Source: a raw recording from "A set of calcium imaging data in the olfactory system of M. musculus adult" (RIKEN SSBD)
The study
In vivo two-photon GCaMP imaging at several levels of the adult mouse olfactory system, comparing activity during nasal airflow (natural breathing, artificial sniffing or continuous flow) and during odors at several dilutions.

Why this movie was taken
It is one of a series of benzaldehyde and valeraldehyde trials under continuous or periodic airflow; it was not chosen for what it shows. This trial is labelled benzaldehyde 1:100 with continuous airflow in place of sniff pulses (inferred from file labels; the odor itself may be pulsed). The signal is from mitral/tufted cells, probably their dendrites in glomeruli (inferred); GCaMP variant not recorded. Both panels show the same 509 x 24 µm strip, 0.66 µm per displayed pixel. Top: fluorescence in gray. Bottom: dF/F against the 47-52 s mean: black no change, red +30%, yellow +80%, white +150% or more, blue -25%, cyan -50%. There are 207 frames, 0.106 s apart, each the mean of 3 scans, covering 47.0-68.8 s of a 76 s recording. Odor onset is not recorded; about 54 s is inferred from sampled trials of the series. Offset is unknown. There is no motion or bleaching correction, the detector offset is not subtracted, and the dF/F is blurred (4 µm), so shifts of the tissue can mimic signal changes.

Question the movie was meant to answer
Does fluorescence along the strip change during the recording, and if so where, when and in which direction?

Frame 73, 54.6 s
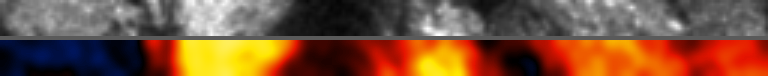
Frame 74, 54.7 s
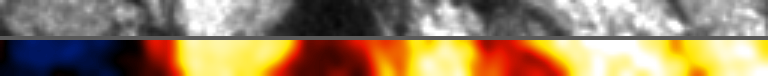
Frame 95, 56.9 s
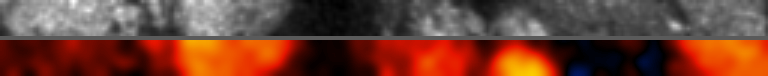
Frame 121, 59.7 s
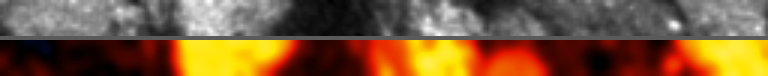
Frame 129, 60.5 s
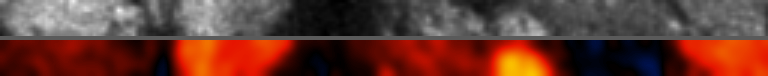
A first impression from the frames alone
One of the strongest glomeruli collapses within a second while its neighbours keep following the odor pulses. Frames: this territory reaches about +130% or more at 54.7 s, is falling by 55.0 s, and is at or slightly below its mean by 55.5-55.7 s. It later gains only about 10% per pulse, although the outermost, gap-side and dome territories still cycle strongly. Its texture stays visible throughout and the boundary with the outermost territory is sharp. Established: sensory neurons can adapt quickly at high odor concentration, and periglomerular cells can inhibit their terminals. Inference: a sensitive receptor driven into desensitization or conduction failure, depolarization block of mitral/tufted cells, or strong presynaptic inhibition confined to this glomerulus. The bulb output would then change from a many-glomerulus pattern on the first pulse to a reduced pattern afterwards, so the first inhalation would carry a different code.

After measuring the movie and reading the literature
One glomerulus answers mainly the first odor pulse
In a mouse given repeated odor pulses, the output-neuron signal of one glomerulus surged on the first pulse and then fell to 6-30% of that response in 6 of 6 trials, while five measured neighbouring areas kept at least about half; the cause was not tested.

Two tests that the proposed cause needs could not be run: lower odor dilutions (every movie offered is 1:100) and a recording of sensory input. One test that was run, adding the airflow and odor responses, did not come out cleanly. The mechanism is therefore untested, and what follows is secure only as a description of one glomerulus in six trials, probably from one mouse.

Seen. In trial 17 a territory about 65 um long brightens with its neighbours on the first odor pulse, decays with a time constant of about 0.20 s, and then barely answers: its eight later pulses are 6-10% of the first. The second benzaldehyde continuous-airflow trial matches (2-9%). The two periodic trials keep about 21% and the two valeraldehyde trials 28-30%. In all, 48 of 48 later pulses are below half the first, against 8 of 240 in five responsive neighbour areas. So near-complete loss is seen in 2 of 6 trials and a partial loss in the other 4.

The contrast is smaller by another measure. Neighbours carry a sustained level, and their later pulse-locked swing is only 0.29-0.69 of their first peak, against 0.10-0.22 here. The outermost area also declines, to about 0.4 of its first pulse. A weak left territory, left out of the neighbour count, also drops in periodic trials.

Processing does not explain it. Each cycle spans about six averaged frames, the unblurred-to-4-um gray panel agrees with the dF/F panel in ratio, a different baseline changes nothing, clipping underestimates this territory's first peak, and tissue shift is under 1 um (corrected here).

Inferred. Fast adaptation of excitatory input is my first choice, at about 50%, and inhibition the main rival at about 30%. Undershoot after benzaldehyde (4 of 4 trials) suits either; elevation after valeraldehyde (2 of 2) suits neither simply. Response strength alone fails as a predictor, because stronger glomeruli keep following. Depolarization block of output cells is unlikely, because calcium returns to baseline or below. Continued cycling with periodic airflow argues against complete sensory silencing, although odor dose per sniff may differ.

The nearest paper I opened, PMC8059884, already reports glomeruli whose input becomes highly adapting at higher concentration while others do not, with output calcium following. PMC4672005 reports abrupt changes in output neurons after the first sniff. The idea that the first sniff carries a different code is thus in print in general form. The source paper could not be examined. What remains new is the speed and depth of loss in this glomerulus and its grading by airflow mode.

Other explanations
1. Inhibition recruited by the first pulse (feedforward, lateral or presynaptic), about 30%. For: Bz con troughs slightly below baseline and X at -0.08 to -0.14 after odor in 4/4 Bz trials; PMC11908152 explains falling concentration responses by inhibition. Against: after valeraldehyde X is +0.21 in 2/2 trials; PMC8059884 finds MT suppression nearly always matched by reduced glutamate and little role for GABA-B in timing. Not separable here.
2. Spike failure in sensory neurons (conduction or depolarization-induced silencing), about 10%. PMC7198493 shows it in OMP-null neurons; Het neurons keep firing. The cycling left in periodic trials argues against complete silencing, unless the odor dose per sniff differs.
3. Depolarization block of M/T cells, about 4%. Sustained depolarization should keep dendritic calcium high (inference), yet it falls to or below baseline in Bz con.
4. First-pulse odor overshoot seen mainly by this receptor, about 4%. Neighbours' second pulses are close to their first; no stimulus trace exists.
5. Focus, drift, clipping, averaging or dF/F artefact, under 2%.

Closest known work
Nearest, opened: PMC8059884, glutamate and calcium in M/T glomerular tufts with repeated 2 Hz inhalation. Same: some glomeruli become highly adapting at higher concentration while others do not, and calcium time courses correlate with glutamate. Left as new: one glomerulus falling to about 6-10% by the second pulse (passages read do not describe so fast a loss), and its dependence on airflow mode.
PMC4672005 (opened): MTC unit responses change abruptly after the first sniff and mimic lower concentration; units, not glomeruli; it cites Lecoq 2009 for peripheral adaptation at high concentration.
PMC6666444 (Lecoq 2009; not available): title and citation only.
PMC11908152 (opened): M/T glomeruli, including benzaldehyde; non-monotonic concentration responses explained by inhibition and stated not to be rapid adaptation.
PMC7198493 (opened): OMP-null receptor neurons silenced by repeated stimuli.
PMC5890244 (opened): strongest M72 ligand gives an early stereotyped transient in sister MT cells; units, no loss over pulses reported in passages read.
PMC4585128 (not opened): habituation after 30 s odor; much slower.

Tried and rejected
Processing of the raw data:
- Averaging 3 scans (0.106 s): about 6 frames per 0.6 s cycle, and neighbours in the same frames show each pulse.
- Blur (4 um) and colour map: affect only the lower panel; the gray panel shows the same loss over about 65 um.
- Excerpt 47-68.8 s: covers the baseline, the response and about 8 s after it.
- Choice of F0: baseline taken at 53-54.3 s gives 0.08 and 0.06 in the two Bz con trials.
- Clipping in gray: 10-12% of X pixels at the first peak in Bz con, so X's first peak is underestimated; up to 14-16% in the outermost area, whose ratio is then overestimated. B and C clip at most 10%, dome none.
- Focus or motion: texture correlation in X after the first pulse is 0.92-0.96, shift at most 0.9 um (corrected for pixel size).
- Duplicate frames: none.
Biology:
- 'The strongest glomeruli collapse': rejected.
- 'Special to benzaldehyde or to this trial': rejected as an all-or-none rule; weaker in valeraldehyde.
- Additive airflow plus odor: failed.
Tests that could not be run: dilution series (all movies 1:100), sensory-input imaging, drug block, stimulus trace, other animals.

